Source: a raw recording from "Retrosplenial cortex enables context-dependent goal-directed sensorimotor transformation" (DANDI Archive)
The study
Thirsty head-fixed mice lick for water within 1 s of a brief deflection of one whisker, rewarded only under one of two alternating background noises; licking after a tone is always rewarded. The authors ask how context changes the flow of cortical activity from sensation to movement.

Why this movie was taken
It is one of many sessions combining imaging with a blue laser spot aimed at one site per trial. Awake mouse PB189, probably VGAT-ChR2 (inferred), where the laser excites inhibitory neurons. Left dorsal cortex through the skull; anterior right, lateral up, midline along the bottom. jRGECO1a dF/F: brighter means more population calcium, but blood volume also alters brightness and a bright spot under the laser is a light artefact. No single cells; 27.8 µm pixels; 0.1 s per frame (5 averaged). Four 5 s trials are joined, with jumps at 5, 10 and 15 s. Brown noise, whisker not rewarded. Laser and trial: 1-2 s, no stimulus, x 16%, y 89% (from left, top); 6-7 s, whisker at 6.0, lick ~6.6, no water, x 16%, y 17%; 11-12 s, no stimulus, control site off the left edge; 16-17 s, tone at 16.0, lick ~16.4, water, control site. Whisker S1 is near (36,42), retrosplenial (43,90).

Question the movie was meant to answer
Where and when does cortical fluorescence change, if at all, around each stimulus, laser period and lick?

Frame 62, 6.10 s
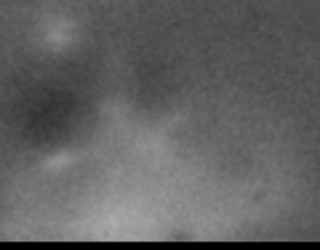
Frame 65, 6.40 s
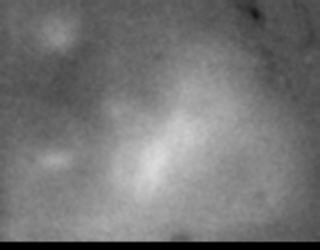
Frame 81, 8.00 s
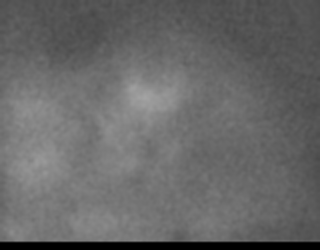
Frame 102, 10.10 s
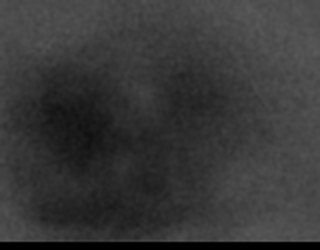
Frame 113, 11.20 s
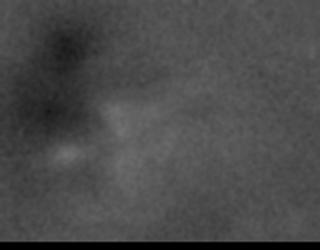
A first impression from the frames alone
Limb cortex, not whisker S1 or tongue-jaw cortex, leads the pre-lick surge to two different cues. Seen: limb cortex is strongly raised at 6.4 s (recorded lick about 6.6 s) and at 16.1-16.2 s (lick about 16.4 s). Whisker S1 rises only modestly, and the mouth focus stands out later than the limb band. The shape is similar after whisker and tone, so the surge follows the action more than the cue. Inference: a postural or limb movement, or its motor command, may be part of the learned lick sequence and precede tongue contact. It could also be a general movement or arousal signal. If it precedes any movement it would be a preparatory signal in an area the task does not obviously need.

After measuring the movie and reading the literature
Limb cortex brightens before licks, but not first
In the few tenths of a second before a thirsty mouse's tongue touched the spout, the limb area of its cortex brightened more than the whisker area in all six cued licks measured, but it was not the first area to change, and moving tissue beside the brain suggests the mouse was already in motion.

The observation has two halves. The title's half, that limb cortex leads, does not hold. Across six cue-locked licks in three movies from two mice, retrosplenial cortex reaches half of its pre-lick rise no later than limb cortex in all six, and frontal motor cortex earlier in five. Mouth cortex follows limb cortex by less than one 0.1 s frame at most, and limb and mouth signals correlate best at zero lag in all five calcium movies. In this movie's whisker trial, whisker S1 rises well before the limb zone.

What does hold is amplitude. Just before the tongue reaches the spout the limb zone is up 7.2% after the whisker cue and 7.8% after the tone, against 4.1% and 1.2% in whisker S1. It exceeds whisker S1 in six of six licks and mouth cortex in five of six, though the brightest point lies in the limb band in only four of six. It also peaks one or two frames before mouth cortex in five of six. Counting a no-stimulus false alarm and a tone lick in another session, early limb rises are 2.9-6.8% in eight of eight licks and at most 1.4% in sixteen no-lick trials.

The likeliest reason is ordinary: the mouse starts to move. Tissue outside the brain shifts before spout contact in eight of eight licks, and all ten longer bouts of such motion coincide with a strong limb signal, including one with no recorded lick. In two licks the limb rise began before the cue or trial, and before the tone here limb cortex was already brightening. Against this, the limb rise preceded detectable motion in two of eight licks. That the paws or trunk moved is inference; no body video was available, and jaw muscle could shift the corner. Blood volume is not excluded, because the only tdTomato movie contains no licks, though its limb signal stayed at or below 1.5%.

The source paper does not discuss limb cortex in the passages found; its averaged maps probably contain the band, and forepaw S1 muscimol did not significantly change licking. Murphy 2020 already linked licking to hindlimb movement and limb-plus-face cortical activity, and Esmaeili 2021 saw limb/trunk areas rise before a delayed lick. What remains new is a slightly earlier peak in limb than in mouth cortex. Its main use is as a caution: the signal in the tenths of a second before a lick probably includes body movement that jaw and whisker tracking would miss (inference).

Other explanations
1. General arousal/movement state with limb cortex merely among the brightest regions (22%). For: zero-lag limb-mouth correlation (0.72-0.85), retrosplenial and M2 no later than limb, brightest point outside the limb band in 2 of 6. Against: a distinct limb band in 4 of 6, followed by a separate mouth focus.

2. Preparatory signal in limb cortex before any movement (about 3%). For: limb rise ahead of corner motion in 2 of 8. Against: no area-specific early onset; motion and limb rise together in the other six or motion is as early; forepaw S1 muscimol had no significant effect on lick probability.

3. Blood volume or brain-motion artefact (about 5%). For: no haemodynamic or motion correction, and tissue visibly shifts exactly during the surge. Against: onset within 0.1-0.2 s is fast for blood flow; in the tdTomato mouse the edge swings over 3% while limb cortex stays at or below 1.5%. But that mouse made no licks and showed no corner-motion bouts by the contrast measure, so this rival is weakened, not excluded.

4. Laser effect: sites differ across licks, rec_16214110 has no laser, and no-lick laser trials lack the surge.

5. Passive cue response: occurs on a no-stimulus false alarm and not on whisker misses; it does explain early wS1 in the whisker trial.

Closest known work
PMC7332290 (Murphy 2020; passages opened), the nearest: widefield GCaMP in head-fixed licking mice; licking bouts were accompanied by large body movements of mouth, hindlimbs and whiskers and GCaMP signals on single trials; behaviour-correlation maps showed areas around limb and facial cortex extending to frontal motor areas; HL cortex was chosen for its link to body movement. Differs: vibration cue, lick withholding; no limb-versus-mouth timing before the lick in the passages read.

PMC8285666 (Esmaeili 2021; passages opened): in hit trials activity rises in motor areas, PPC and limb/trunk areas toward the auditory go cue. Differs: imposed delay, orofacial areas first suppressed.

PMC8324299 (abstract only): movement-related activity across dorsal cortex in a wheel task.

PMC6768091: tried, not in the open collection.

LEFT AS NEW: only that the limb band peaks 1-2 frames before mouth cortex in 5 of 6 immediate licks to either cue.

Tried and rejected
Limb-first onset: rejected by half-rise times and zero-lag cross-correlation. My first statement that the limb zone is always the brightest was wrong: 4 of 6 cue-locked licks. Normalised curves in a check suggested limb ahead of mouth in 5 of 6, but that measure mixes early peak with onset.

Raw-data handling: averaging 5 frames to 0.1 s cannot create the surge but could hide a lead shorter than 0.1 s, and indicator kinetics differ little from that scale. The joins at 5, 10 and 15 s are 1 s from each cue. The constant per-pixel subtraction does not alter changes over time. Uncorrected motion and blood volume could add to amplitude. Excerpting gives only eight licks. White clipping affects a few frames. Mean edge brightness was insensitive to motion in most movies and was replaced by high-pass corner contrast.

